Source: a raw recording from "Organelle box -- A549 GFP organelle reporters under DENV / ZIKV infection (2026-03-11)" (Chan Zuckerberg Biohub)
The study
Live A549 human lung adenocarcinoma cells, each well carrying one GFP-tagged organelle marker, were imaged in 3D every 6 hours on a spinning-disk confocal, either uninfected (two wells) or infected with Dengue or Zika virus. The collection allows organelles and cell shape to be compared between these conditions over time.

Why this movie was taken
It is one field of uninfected control well A3, to be compared with infected wells C3 (Dengue) and D3 (Zika); B3 is the other control well. Left panel: GFP-tagged PNPLA2, a marker for lipid droplets, as a maximum projection that may not span the cells' whole depth, shown with gamma 0.7 and fixed contrast; the brightest parts can saturate. Right panel: label-free phase of the same field, one plane, reconstructed from brightfield. Scale 0.353 µm per pixel. There are only 4 frames, at 0, 6, 12 and 18 h after the first, so cells can move, divide or detach unseen in between. Bleaching, drift and focus are not corrected. The field was not chosen for what it shows and may be uneventful.

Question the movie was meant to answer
Without virus, what do the PNPLA2-GFP signal and the cells' number, shape and position do over 18 h, if they change at all?

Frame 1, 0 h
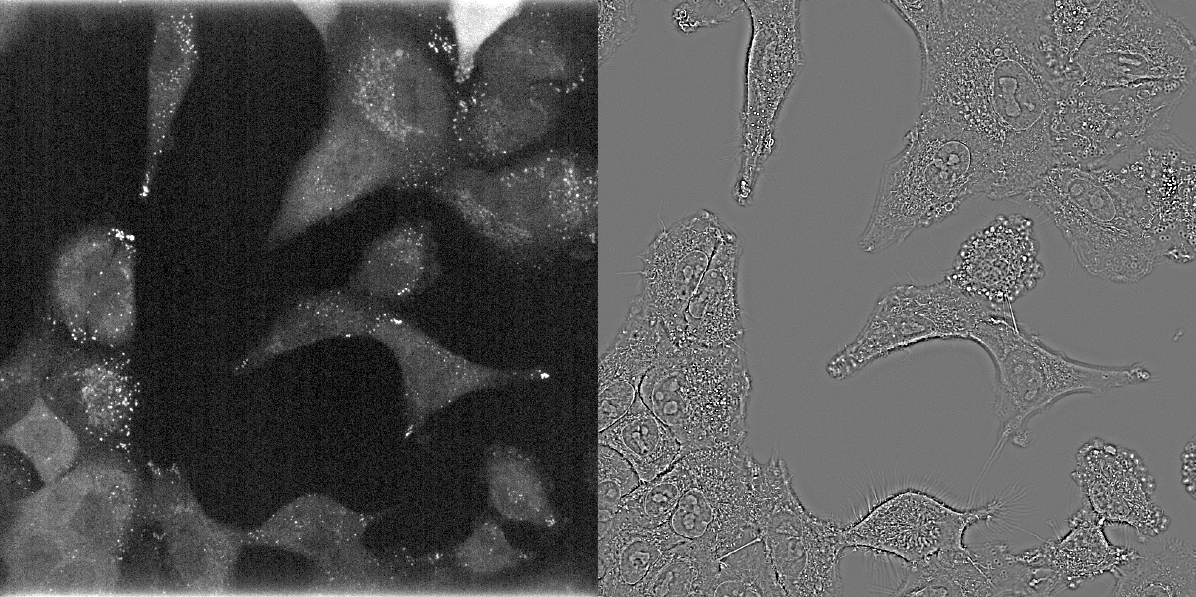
PNPLA2 (adipose triglyceride lipase, ATGL) cuts the first fatty acid from stored triglyceride. In other cells it moves between cytosol, ER and lipid-droplet surfaces, where the co-activator ABHD5 stimulates it and G0S2 or HILPDA restrain it, so that stored fat is released to match demand for energy and membrane. Dengue is known to exploit droplets and their breakdown; this uninfected well shows how droplets and cell shape behave without that pressure.

At the start, the A549 cells are mostly well spread and subconfluent, forming epithelial islands around open substrate (roughly 40% of the field), with intact nuclei and prominent nucleoli in phase. PNPLA2-GFP occupies two pools: a diffuse one filling the cell bodies, and small puncta that are probably enzyme-coated droplets. The puncta gather beside some nuclei, along cell margins and at the tips of elongated cells, whose tapered ends suggest migration or tail retraction. Marker level differs greatly between neighbours, one cell at the upper edge being far brighter, so expression is uneven and puncta alone do not measure fat content or lipase activity. Two compact cells with knobbly, granular surfaces, and part of a third at the field's edge, are contracted or blebbing; whether they are detaching, dying or due to respread cannot be told yet. Fine fibres fringing a cell at the lower island probably mark recently retracted edges.

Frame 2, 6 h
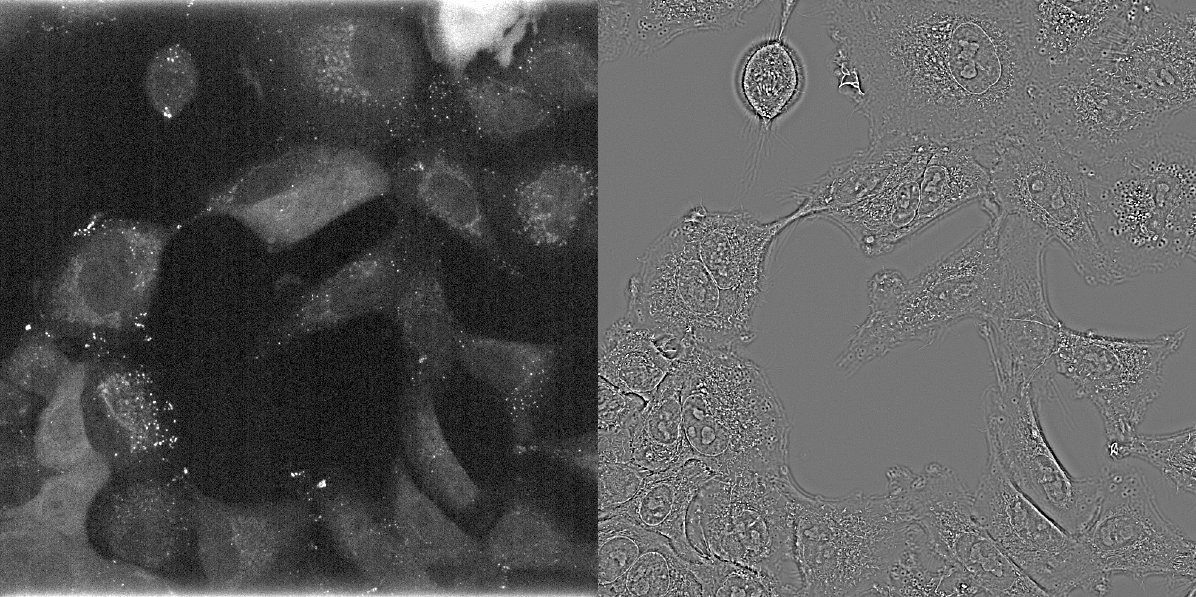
The uninfected cells are rearranging and probably dividing: by 6 h they have spread into the open substrate and built a chain linking the upper and lower islands, while a thin, stretched process ties the left island to the upper group. Open substrate falls by about a third, probably through actin-driven protrusion and new contacts. Beside the upper gap, the tapered cell with moderately strong diffuse PNPLA2-GFP, which had one nucleus, now has two apposed nuclei within an area of the same marker level, most simply a division during the gap. The knobbly cells are no longer recognisable and spread cells occupy much of their area, so respreading is plausible, though detachment is not excluded. Near the upper edge, the formerly elongated cell has apparently contracted into a compact oval, leaving retraction fibres at its poles; this could be mitotic entry or retraction, as no chromosome plate is clear.

PNPLA2-GFP keeps its diffuse and punctate pools, and droplet-like clusters still sit beside several nuclei. One cell shows a perinuclear rim, possibly ER-associated enzyme. The very bright cell now has a ragged, lobed outline, perhaps ruffling or damage. Puncta per cell area drop by about a third, while their total falls by only about a fifth; spreading explains part of this, and focus may contribute, so droplet loss cannot be inferred.

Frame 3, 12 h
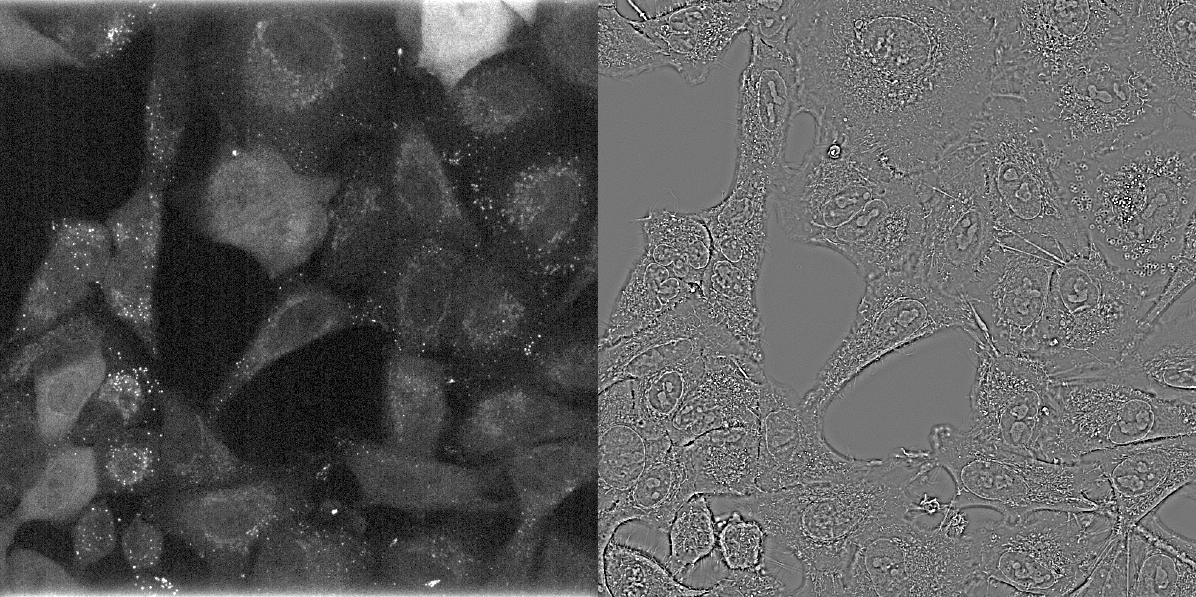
The uninfected cells keep closing the open substrate and probably proliferating: the upper group is now nearly continuous, and one elongated cell stretches down to the lower island, splitting the central gap in two. A column of narrow cells also joins the left island to the upper group. In that island, the two apposed cells with one nucleus each are replaced by two bodies that together hold at least four nuclear profiles, with PNPLA2 puncta gathered at opposite ends of each body; division of both is likely, though some nuclei are lobed and arrivals are not excluded. The compact oval cell is gone from its place; whether it respread into the column, divided or detached is hidden by the gap. In the lower left, two small, granular cells of similar size sit side by side, probably new daughters, though retraction is possible.

The very bright cell now has a smooth outline with a tapered end and is less saturated, so its earlier raggedness was more likely reversible rounding or ruffling than lethal damage; a second strongly marked body abuts it across a thin seam, perhaps a sister. A cell near the right edge keeps its ring of PNPLA2 puncta; its round phase granules have spread outward, and many coincide with puncta, so at least part of them are probably droplets. Cells are reorganising without an evident shared change in droplet-associated PNPLA2.

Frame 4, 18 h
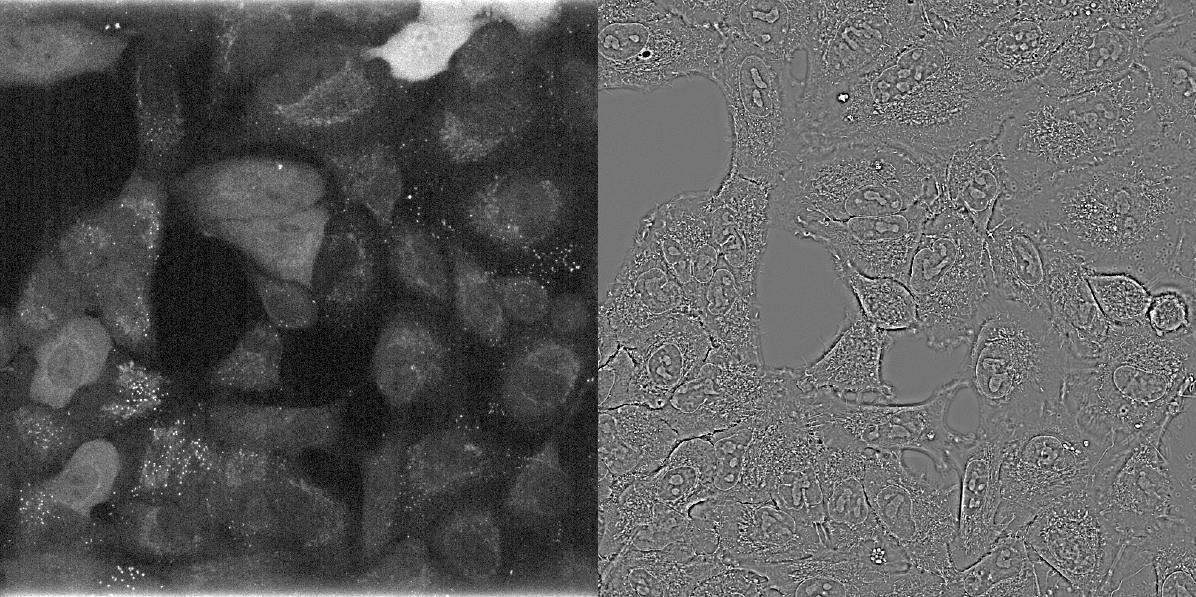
The uninfected cells have kept closing the sheet, leaving roughly a tenth of the field open: the lower-central gap has shrunk to small holes between neighbours, although the central and upper-left spaces remain open. Beside the central gap, the area of moderately strong diffuse PNPLA2-GFP, which already held two apposed nuclei, is now split by a thin dark seam into two cells of matching level. This is a border becoming visible between probable sisters from an earlier division that share inherited marker, rather than a new division. The elongated bridge has given way to a compact cell and a triangular one, through retraction or division. Near the right edge, a round, sharply rimmed cell touches a compact neighbour; it could be mitotic, newly divided or detaching. The two compact lower-left cells have apparently respread, which favours the daughter reading.

PNPLA2 puncta are now spread across broader lower-left cells, while the right-edge cell's ring and coarse granules have faded, perhaps through lipolysis, dispersal or focus; a group of bright puncta persists just outside its lower margin, so dispersal may account for part of this. These opposing local changes, with both pools persisting, suggest cell-by-cell redistribution or turnover of droplets rather than a shared shift since 12 h.

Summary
PNPLA2 releases fatty acids from droplet triglyceride, and its GFP-tagged form occupies a diffuse pool and droplet-like puncta in these uninfected A549 cells. At 0 h the cells form separate islands, with about 43% of the field open; this falls to about 30, 14 and 9% at 6, 12 and 18 h. By 6 h they have spread and linked the upper and lower islands, probably through actin-driven protrusion; one tapered, marker-rich cell has become a pair with two apposed nuclei, probably by division, and one elongated cell has apparently become a compact oval with retraction fibres. By 12 h the upper group is nearly continuous, an elongated cell divides the central gap, the left island's two nuclei have become at least four, and two compact lower-left cells look like possible daughters. By 18 h the lower-central gap is nearly closed, and a visible seam separates the marker-rich pair. Both marker pools persist throughout, but their balance differs between neighbours: puncta and coarse granules fade in the right-edge cell between 12 and 18 h, while lower-left cells keep or gain puncta. Fat turnover itself was not measured.

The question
The movie answers this partly. Without virus, cells visibly spread, changed position and shape, and filled most of the open substrate (0 to 18 h). Counted by eye, cells rise from under 30 to about 45, but proliferation and entry from outside cannot be fully separated; the best division candidates are the marker-rich pair (0 to 6 h) and the left-island pair (6 to 12 h), and no chromosome separation was seen. PNPLA2-GFP kept diffuse and punctate pools in all four frames. The total of resolvable puncta at 18 h was close to that at 0 h, after a dip of about a fifth at 6 h. Puncta per cell area fell by about a third, nearly all of it before 6 h, which fits puncta shared among more, flatter cells but could include bleaching or focus change. In one field of the other control well, density stayed flat, so no general droplet trend is shown. Six-hour gaps and overlapping cells prevent firm lineages. Comparison with the infected wells must allow for this crowding.

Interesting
1. Several cells with strong diffuse PNPLA2-GFP, including the marker-rich pair present from 6 h, show few puncta. Excess lipase might deplete or shrink droplets: overexpressed ATGL-GFP made droplets smaller in HeLa cells (PMC3138737), and extra ATGL cut droplet content by 20–24% in a hepatoma line (PMC7316345). However, a maximum projection would hide puncta no brighter than the diffuse signal. Confidence is low to moderate. Neutral-lipid dye across expression levels, with or without a PNPLA2 inhibitor such as NG-497 (human-selective, PMC9011347), would test it.

2. The right-edge cell's coarse phase granules cluster near the nucleus at 6 h, spread by 12 h and fade by 18 h. Many coincide with PNPLA2 puncta at 6 and 12 h, which favours droplets over vacuoles for at least part of them, so this could be droplet dispersal and lipolysis; identity across gaps is inferred and focus may contribute. Confidence is low to moderate. Imaging every 10 minutes with lipid and lysosome dyes would distinguish these.

3. At 0 h, bright puncta mark the tips of elongated cells. Droplets may collect where tails retract, or PNPLA2 may be concentrated in membrane there. The location is clear; the cause is uncertain. Fast imaging with lipid dye and a membrane marker, plus microtubule disruption, would test transport.

